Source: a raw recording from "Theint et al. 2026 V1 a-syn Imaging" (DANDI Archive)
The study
Lewy body dementias involve alpha-synuclein aggregates in cortical neurons and impaired visual perception. Thy1-jRGECO1a mice had primary visual cortex (V1) injected with alpha-synuclein pre-formed fibrils, which seed aggregates, or a control solution, and were imaged awake through a cranial window over following months.

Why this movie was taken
It is one of many recordings, of spontaneous activity or grating viewing; nobody chose it for what it shows, and it may be uneventful. Head-fixed mouse 308, 5 months after injection (fibrils or control not stated), V1 upper layers, 200 µm deep. Left: two-photon fluorescence of jRGECO1a, a red calcium indicator that brightens in neurons and processes when they fire; it does not report aggregates. Right: same field, dF/F above each pixel's 30th percentile, black 0% to white +60%; faint flickering grain is photon noise. By protocol, gratings in one of 8 directions were shown to the opposite eye for 1 s, with 3 s gray between; onsets and directions are not in the file. 150 frames, 0-59.6 s, four 10 Hz raw frames averaged each (0.4 s), smoothed, rigidly aligned; motion in depth and bleaching uncorrected. Pixels 1.1 µm (before or after resizing not stated). Fixed contrast; picture may be rotated or mirrored.

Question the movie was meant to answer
How does cortical alpha-synuclein pathology affect, if at all, neuronal activity during visual stimulation?

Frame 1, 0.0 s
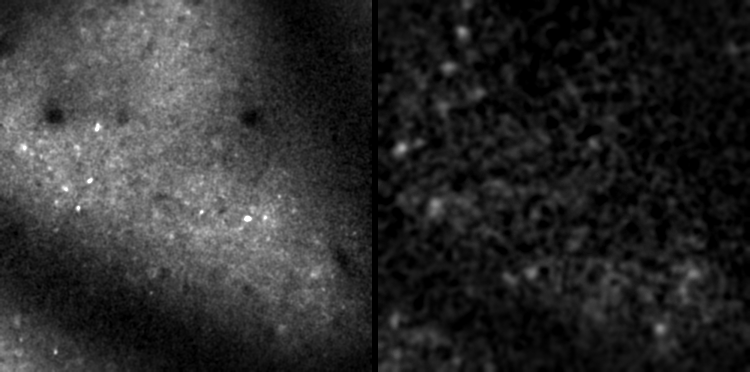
The system is a patch of superficial visual cortex, probably layer 2/3, in an awake mouse. Excitatory neurons here receive thalamic and local cortical input, and many in mouse V1 fire best to particular grating orientations or directions. Each burst of spikes lets calcium in through voltage-gated channels. jRGECO1a binds it and brightens within tenths of a second, then fades more slowly as calcium is cleared, so the movie shows firing indirectly. The experiment asks whether alpha-synuclein pathology alters this activity; one recording of unstated treatment cannot settle that.

Dense, diffuse jRGECO1a signal comes from neuropil, the mesh of dendrites and axons, with few cell bodies standing out. The broad dark bands are probably shadows of overlying pial vessels, and the round dark holes vessels diving into the cortex. Most of the small, very bright puncta have no matching dF/F signal, so they are probably stable fluorescence such as lipofuscin or indicator accumulations rather than firing cells; they cannot be read as aggregates.

The network looks quiet now. A few scattered, roughly soma-sized spots sit modestly above baseline, including one near the lower edge of the well-lit tissue, while the neuropil shows no strong common rise. Whether a grating is on is unknown.

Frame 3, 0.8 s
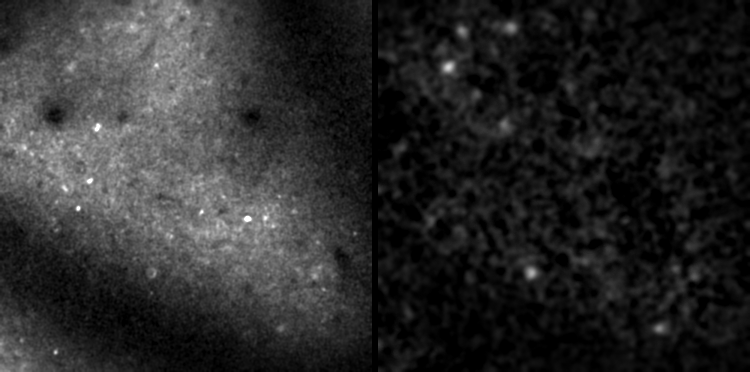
A handful of individual neurons probably fire while the surrounding network stays quiet. The clearest is a cell at the margin of the lower vessel shadow. Its dF/F was weak at first and is now distinctly higher, and its jRGECO1a signal forms a small ring. That is a soma whose cytoplasm holds the indicator around a darker nucleus, so this spot is a cell body rather than a neurite or deposit. A second roughly soma-sized spot, near the upper left, rose within 0.4 s and has stayed up, as expected when calcium enters faster than it is cleared.

Spots near the left edge faded, including one on a bright punctum that dimmed too, so not every bright spot is stable and this one may be a small active soma. Most other puncta keep their brightness and sharpness, so the plane is holding its depth and the ring is unlikely to be a cell merely drifting into focus. The neuropil shows no sustained rise, so nothing here marks a field-wide grating response.

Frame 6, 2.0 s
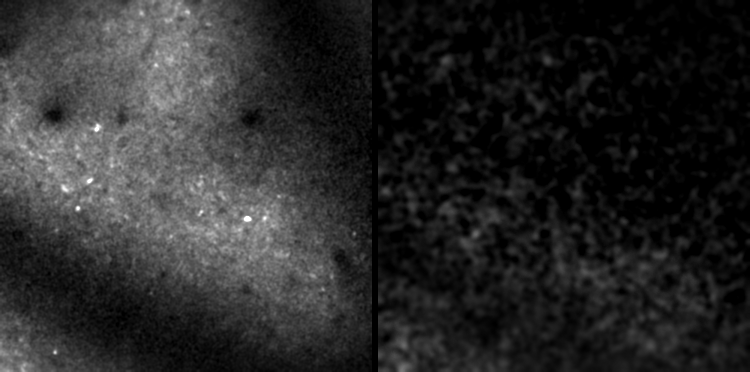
The tissue brightens diffusely for about a second while the few active neurons fall silent. Diffuse dF/F rises at 1.2 s, peaks at 1.6 s and is ebbing by 2.0 s, most in the lower tissue and even in the vessel shadow, while the upper right is back at baseline. The rise is about 6% in the bright upper tissue, 10-12% in the lower tissue but about 20% in the dim vessel shadow. Firing of in-focus neuropil alone should not be strongest there, so much of it is probably added light: out-of-focus fluorescence or stray light, for example from the stimulus screen. Neuropil in V1 does respond to gratings in other work (PMC5519560), and synaptic input could add to it here.

The bright puncta and vessel holes stay equally sharp, so the plane has not moved in depth. The ring-shaped soma at the shadow margin and the other soma-sized spots fade or vanish by 1.2-1.6 s. In Thy1-jRGECO1a mice the indicator's half-decay is only 0.11-0.18 s (PMC6181368), so calcium clearance alone can remove a transient between two frames here.

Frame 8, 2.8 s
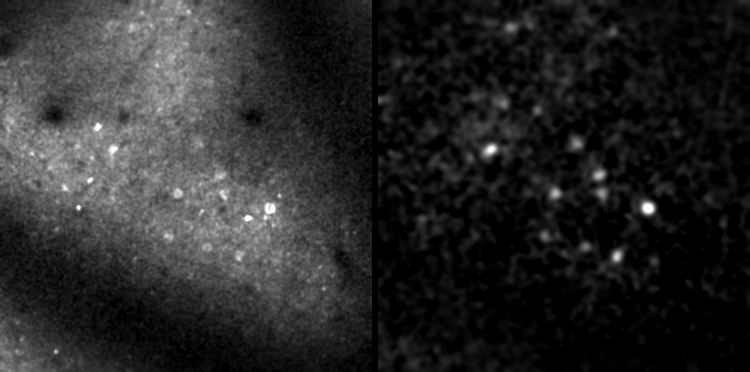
A sparse group of neurons in the upper layers fires within less than a second while most of the tissue stays quiet. By 2.4 s the diffuse dF/F has gone and three somata rise weakly. By 2.8 s two somata reach the +60% display limit, one beside the brightest punctum and one farther left, and roughly half a dozen others have joined them. Several form rings in the jRGECO1a image, so they are cell bodies with indicator around a darker nucleus.

Many bright puncta and the penetrating-vessel holes hold their places and brightness, and the soma beside the brightest punctum was already faintly visible before it brightened. Calcium entry from bursts of spikes therefore explains these cells better than refocusing.

Shared visual drive, perhaps from a grating, or a spontaneous ensemble could recruit such scattered cells together. The group fires about 1.2 s after the diffuse brightening peaked, which could be a stimulus-related sequence, but one pairing without onset times cannot show that.

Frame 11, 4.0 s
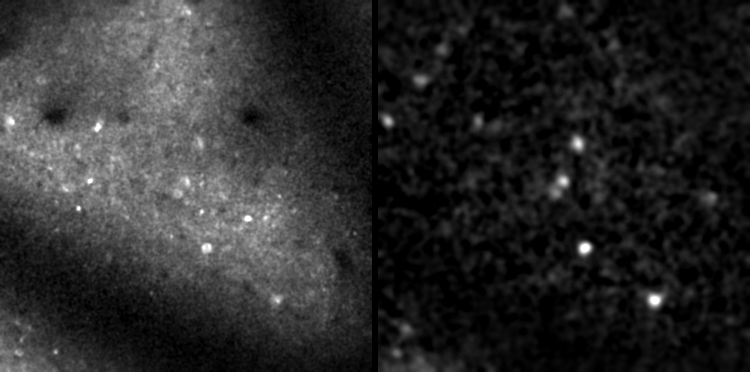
Activity passes from one sparse set of neurons to another: as the cells recruited by 2.8 s fall quiet, others fire. The soma beside the brightest punctum dims by 3.2 s and is lost by 3.6 s, as expected when spiking stops and calcium is cleared. Meanwhile a neuron nearer the lower vessel shadow climbs from weak at 2.8 s to the display limit by 3.2 s, peaks at 3.6 s, then eases slightly. A faint line leaves its soma at the peak, possibly a dendrite sharing the calcium rise, though near the noise. By 4.0 s another soma at the shadow margin has also reached the limit, and a few elsewhere have brightened.

Several bright puncta and the vessel holes stay put without a broad dF/F shift, so staggered firing explains this better than refocusing.

Changing grating drive or spontaneous turnover could produce this sequence.

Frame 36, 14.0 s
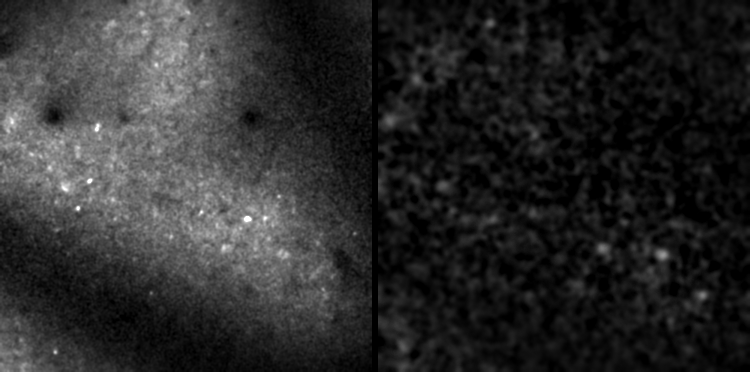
The network has returned to near quiet after rounds of sparse firing that begin to keep time with the 4 s stimulus cycle. After the first diffuse brightening at 1.6 s, others peaked near 5.6, 9.2 and 13.6 s, each lasting about a second. Puncta stay sharp, so depth movement does not explain them. They reach the vessel shadow strongly, so much is probably stray screen light or out-of-focus fluorescence, with neuropil firing possibly added.

Cells follow the same clock. The somata beside the brightest punctum and to its left, strong at 2.8 s, responded again, more weakly, at 6.8 s. At 10.4-10.8 s dF/F fell almost everywhere; by 11.2 s two adjacent cells and the surrounding neuropil brightened toward the upper left, and other somata joined by 11.6 s. This could be clustered input to a patch of cortex.

The strong neuron near the lower vessel shadow, active at 4.0 s, fired again: weak at 11.2 s, past the display limit at 12.4 s and largely gone by 13.6 s. Its return among stable puncta supports repeated spiking by one cell. Now only three weak soma-sized responses remain in the lower tissue. Repeated gratings are the likeliest pacemaker, though which part of the cycle holds the grating cannot be told.

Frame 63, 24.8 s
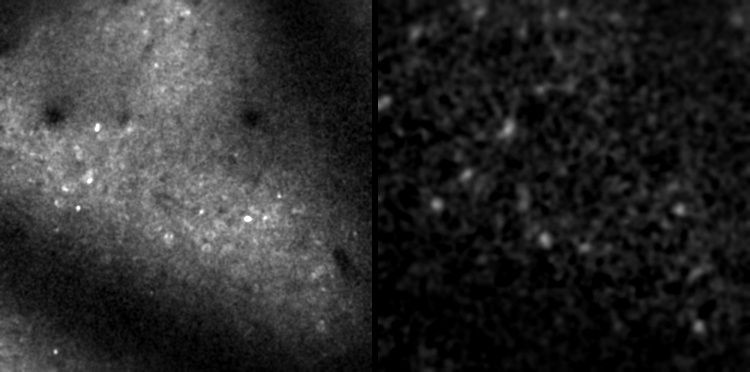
Sparse neurons keep firing in rounds paced at about 4 s, around a deep field-wide dip that is probably mostly non-neuronal. The diffuse brightening recurred near 17.6 and 21.6 s, on the schedule set since 1.6 s. About 1.2 s after the first of these, at 18.4-18.8 s, the soma left of the brightest punctum and the cell beside that punctum fired again, as they had at 2.8 and 6.8 s, and both returned at 23.6 s. Such repeats favour neurons driven by the stimulus cycle.

At 20.8 s two other somata responded strongly. The one in the lower tissue had faded by 21.6 s, while the one at the upper edge stayed up longer and was still weakly raised. From 22.4 to 23.2 s dF/F sat about 10% below its usual level nearly everywhere, even in the vessel shadow, while puncta stayed sharp. This rules against defocus; blood absorption or changed light fits better. In other V1 recordings gratings lower even a calcium-insensitive signal through blood absorption (PMC12119086). Neuropil quieting may contribute.

By 24.0 s the baseline had recovered and the lower soma was bright again. At 24.8 s the strong neuron near the lower shadow is fading from its 24.4 s peak while a neighbouring ring rises, as expected for separate spike bursts.

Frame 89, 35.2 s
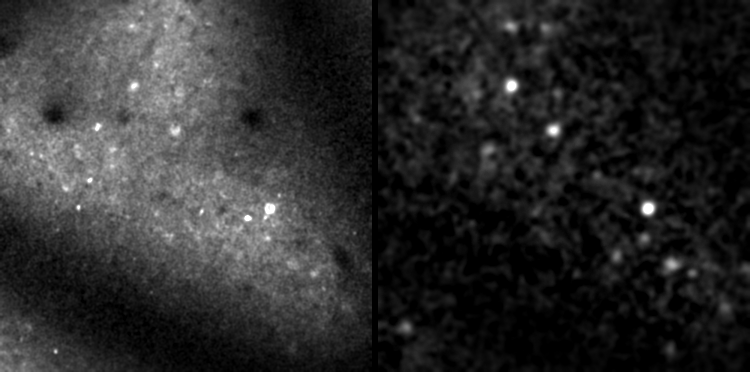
The same neurons return in staggered turns, and the network nearly falls quiet between sparse rounds. From 31.2 to 32.0 s a soma between the penetrating vessels exceeded the display limit, and two others peaked by 32.0 s. The upper neuropil brightened by about 10% while the lower vessel shadow rose less, so shared synaptic input probably contributed. As these cells faded, two others peaked near 33.2 s; both had fired together at 28.8-29.2 s, one cycle earlier. By 33.6 s little remained beyond the diffuse brightening, which had also come near 25.6 and 29.6 s.

By 34.4 s the neuron beside the brightest punctum formed a jRGECO1a ring. It is the cell active at 2.8, 6.8, 18.4 and 23.6 s. It peaked at 34.8 s and stays beyond the display limit now, as expected if a strong burst loads calcium faster than the cell clears it. The soma to its left, its frequent partner, rose with it and is already fading as two more rise. One of these had responded at 31.2 s, so the same cell can join successive rounds with different strength.

This 4 s spacing and the repeated partners make grating drive the likeliest cause, with direction tuning perhaps varying the membership. Some firing between rounds may be spontaneous.

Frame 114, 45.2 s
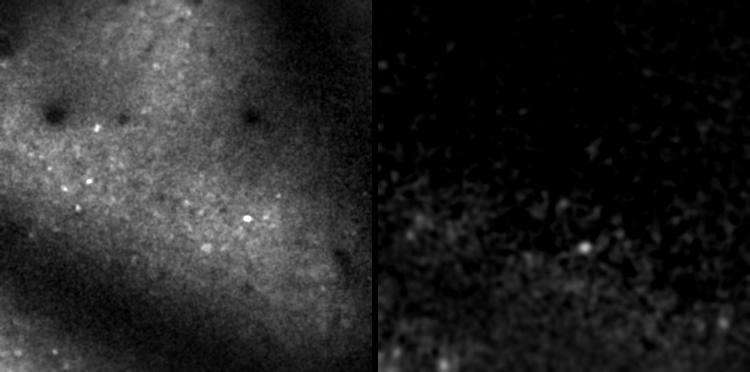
The neurons continue their cycle-paced firing, and at the end the tissue also begins to move out of focus. The three strong neurons of 35.2 s are quiet by 41.2 s. The strong neuron near the lower vessel shadow fired again past the display limit at 39.6 s. At 41.2 s the central soma that peaked at 33.2 s, two cycles earlier, is bright again; its signal halves within 0.4 s, as expected once calcium is cleared. From 42.4 to 43.2 s another soma stays bright as several neighbours join, then falls near baseline by 43.6 s, and other scattered cells respond at 44.0 s.

The diffuse brightening came on schedule near 37.6 and 41.6 s, but this time it persisted in the lower tissue and shadow until 43.2 s. Sharpness dips slightly at 42.8-43.2 s, so a small shift of the plane may have prolonged it.

At 44.8 s many small puncta abruptly dim, which neurons cannot cause, so the plane has clearly shifted; it is only partly restored now. The strong neuron near the shadow is lit at 44.8 and 45.2 s. Its known site favours firing, but its brightness cannot be trusted while focus changes, and the darkening of the upper tissue may be partly defocus.

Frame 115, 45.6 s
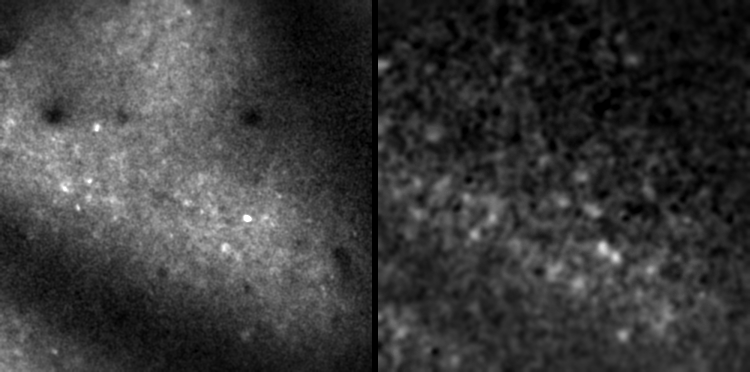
The imaged plane probably slips out of focus again, just as the recurring field-wide brightening arrives. After partly recovering at 45.2 s, many small puncta dim once more, although the brightest one and the vessel holes hold their places, so the tissue has moved mainly in depth rather than sideways. Diffuse dF/F jumps within 0.4 s, by about 10% in the upper tissue and somewhat more in the lower tissue and vessel shadow. It falls 4 s after the 41.6 s rise, in step with all the earlier ones, so the stimulus cycle probably contributes and this is not only movement.

The strong neuron near the shadow has vanished from both the jRGECO1a image and dF/F. Calcium clearance is fast enough to do that in one frame, and defocus would hasten it, so its preceding signal can still be a real burst.

Two adjacent, roughly soma-sized spots now appear just beside it, with weaker ones scattered through the lower tissue. One lies where a soma brightened at 42.0 s, at a similar point in the cycle, and the other where a cell responded at 2.8 and 34.8 s. Known sites favour neurons that can fire, but refocusing could raise them too.

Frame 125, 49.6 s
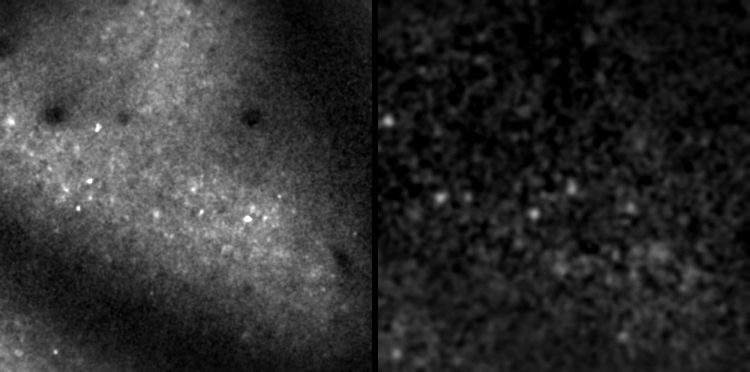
Individual neurons fire in turn as the plane returns to focus and the field-wide brightening ebbs and comes again. By 46.4 s the puncta are sharp again, and dF/F has fallen below its usual level in the upper tissue and near it in the lower vessel shadow. The dip follows the 45.6 s rise, as at 22.4 s, and with focus restored blood absorption, changed light or neuropil quieting fits better than defocus. The two adjacent spots of 45.6 s fade with the refocusing, so whether they were firing stays unresolved.

One soma beside the leftmost penetrating vessel nears the display limit despite the dip, reaches it at 46.8 s and is lost by 47.6 s. The same cell was active at 44.0 s. A local spike burst, then calcium clearance, explains this.

With the baseline higher, two central somata brighten strongly by 48.4 s, and the repeatedly active ring beside the brightest punctum peaks again. At 48.8 s the upper soma is fading, the lower persists and another lights up. A close neighbour of the strong neuron near the shadow is active from 47.6 to 49.2 s while that neuron stays silent. By 49.6 s these have faded, different cells respond and the diffuse brightening recurs on its 4 s schedule. Puncta stay put, favouring staggered spiking.

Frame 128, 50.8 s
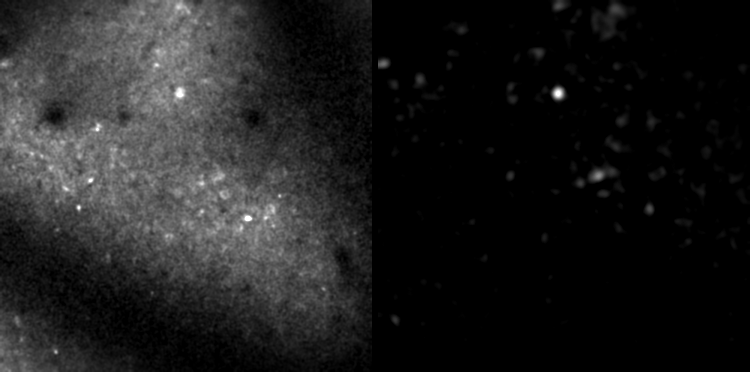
One neuron between the penetrating vessels fires a strong burst as the field-wide brightening of 49.6 s gives way to a dip. Its soma is indistinct at 50.0 s, near the display limit by 50.4 s and beyond it now, as expected while calcium enters faster than it is cleared. It has fired before at the same place, at 11.6, 18.8, 27.6, 30.8 and 39.6 s, mostly at a similar point of the 4 s cycle, so it is probably stimulus-driven. A second soma at the left edge peaks at 50.4 s and is already fading. The cells of 49.6 s dim by 50.0 s and are mostly lost by 50.4 s, which fits calcium clearance.

By 50.8 s dF/F has dropped to about 8% below its usual level through the lower tissue and vessel shadow, while weak patches persist above. The puncta are sharp, so defocus does not explain this; changed light, blood absorption or neuropil quieting could.

Several jRGECO1a rings now stand out near the brightest punctum, with only modest dF/F. One belongs to a cell that fired at 3.2 and 18.8-19.2 s, also during this part of the cycle. With the plane steady, weak firing is likelier than refocusing for these somata.

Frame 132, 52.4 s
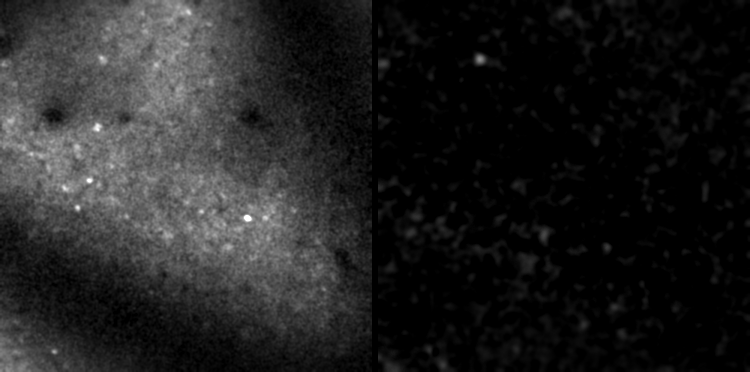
The strong neuron between the penetrating vessels stops its burst and clears its calcium while others fire briefly. Its dF/F falls by 51.2 s, lingers weakly at the same place through 52.0 s and is lost by 52.4 s. That tail supports real spiking. The rings up and left of the brightest punctum vanish by 51.2 s as well, while the puncta are still sharp and the lower tissue recovers from its dip, so those somata also probably fell quiet rather than slipping out of focus.

By 51.6 s the repeatedly active ring-shaped soma beside the brightest punctum peaks, with one toward the upper left and two in the lower tissue. Another nearby soma flares at 52.0 s. By 52.4 s only the upper-left cell clearly persists.

Staggered onsets favour separate spike bursts. Several small puncta dim mildly at 51.6-52.4 s, most at 52.0 s, so a slight depth shift may have hastened the last losses, although the indicator's quick decay could clear these cells unaided. Grating drive may recruit this group, which follows the 50.4-50.8 s responses within the same cycle.

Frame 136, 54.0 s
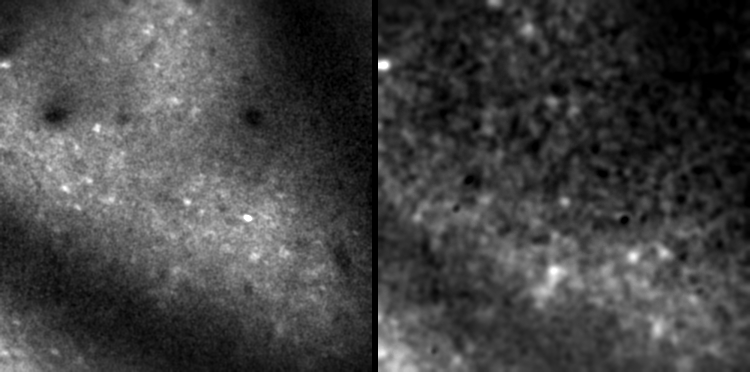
The recurring field-wide brightening returns, and by its end the plane is also drifting out of focus. Diffuse dF/F rises across the field at 53.2-53.6 s, 4 s after the last rise, and the puncta are still nearly as bright as before, so it begins on the stimulus cycle rather than with movement. By 54.0 s it concentrates in the lower tissue and reaches the vessel shadow, while the far upper right stays low. Now many small puncta have dimmed, leaving dark spots in dF/F at some of them, so defocus has probably been added and enlarges this rise beyond the earlier ones. Synaptic input to the lower neuropil could still contribute.

A central soma appears weakly at 52.8 s, exceeds the display limit at 53.2 s and is mostly gone by 53.6 s. It is the cell that fired at 33.2 and 41.2 s, at the same point of the 4 s cycle, which favours a stimulus-driven spike burst over refocusing. The upper-left cell, active since 51.6 s, fades through 53.6 s and is gone by 54.0 s, consistent with dwindling spiking and calcium clearance.

One lower soma appears at 53.6 s and persists beside a new neighbour. It also responded near 5.6, 14.0 and 22.0 s, at a similar phase, so it probably fires. A left-edge spot, active at 50.4 s, flares again at 54.0 s.

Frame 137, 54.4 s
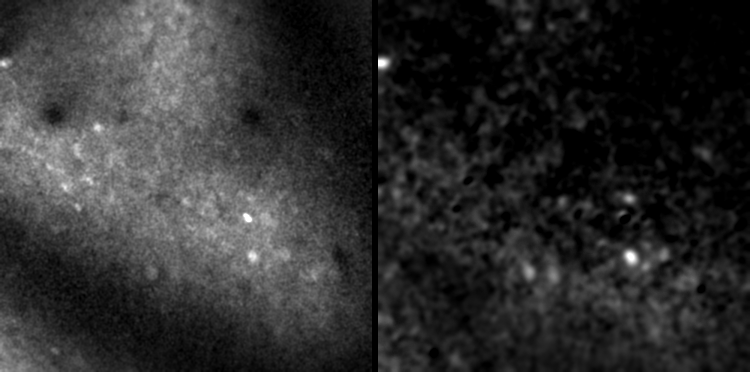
The imaged plane is farthest from its usual focus, and one neuron likely fires through the shift. Diffuse dF/F collapses within 0.4 s, partly because the recurring brightening is ending: the upper tissue returns to about its usual level, and the lower tissue and vessel shadow lose more than half of their rise. Several small jRGECO1a puncta, including those in the upper tissue, fade or vanish, while the vessel holes and brightest punctum stay nearly in place. Stable fluorescence should not disappear as neurons quiet, so this supports defocus; a bright-dark pair at the brightest punctum suggests slight sideways movement too.

Against this loss, a spot just below the brightest punctum, already raised at 54.0 s, exceeds the display limit. Continued calcium entry in one soma is the likelier cause, but its compact jRGECO1a signal could also be sharpened by refocusing. The brightest lower patch of 54.0 s weakens beside a newly distinct neighbour, and a spot appears above the punctum; firing and refocusing are inseparable there. The left-edge spot persists at a site that was also active at 42.0-42.4 and 50.4 s, so a repeatedly firing cell is plausible there.

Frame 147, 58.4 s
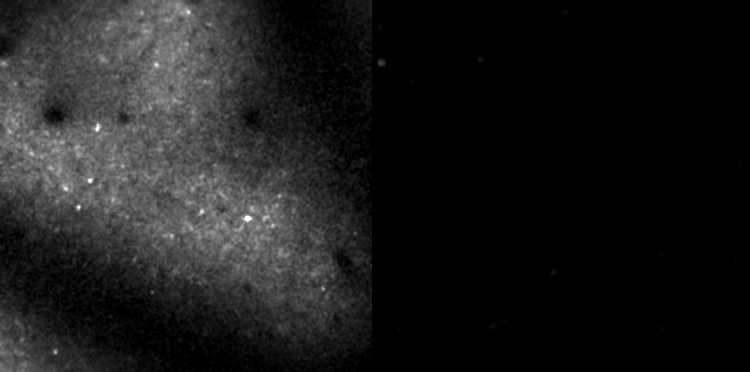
Several neurons fire in staggered turns once the plane steadies, before the next cycle-paced brightening and a deep dip. At 54.8 s many puncta are sharp again and the strong spot of 54.4 s, though dimmer, is still there. It therefore survived the return of focus, which strengthens the case for firing; it is nearly lost by 55.2 s, when focus briefly softens again. From 55.6 s the puncta stay sharp.

At 55.6 s two somata in the upper tissue peak. By 56.4 s the lower has vanished while the one at the upper edge, where a cell responded at 20.8 s, is dimming. Cells at the left and centre now brighten, and by 57.2 s little remains beyond one central soma. With puncta steady, this turnover favours separate spike bursts.

Diffuse dF/F then rises nearly everywhere at 57.6 s, even in the vessel shadow, 4 s after the 53.6 s rise, and falls 10-15% below its usual level by 58.4 s. With sharp puncta this is not defocus. Its timing ties the rise to the stimulus cycle, as screen light, neuropil input or both; blood absorption could deepen the dip. This dip can hide weak activity, so the darkness does not prove silence.

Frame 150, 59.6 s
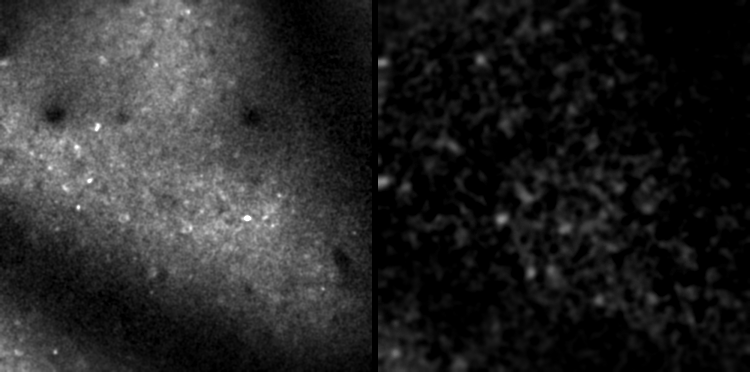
Sparse neurons fire in turn as the field-wide dip lifts. By 58.8 s a cluster of somata forms jRGECO1a rings up and left of the brightest punctum, and another brightens between the penetrating vessels. These rings were indistinct at 58.4 s, so baseline recovery alone does not explain them. Most puncta keep their brightness, so refocusing is unlikely either, and the cluster probably fires weakly, about 1.2 s after the last diffuse brightening, the time at which cells were often recruited before. Most weaken by 59.2 s, while a ring-shaped soma at the lower shadow margin, weak at 58.8 s, peaks sharply. It lies where the first clear ring appeared at 0.8 s, so the same neuron has probably fired again. It lingers weakly at 59.6 s beside a newly raised neighbour. That rise and residual tail favour a spike burst followed by calcium clearance.

By 59.6 s weak, mottled dF/F spreads through the lit tissue but stays faint in the vessel shadow. Neuropil input could contribute, as could brightness changes.

The recording ends with activity that keeps time with the 4 s grating cycle, but without the grating's exact onset, its direction or any measure of pathology.

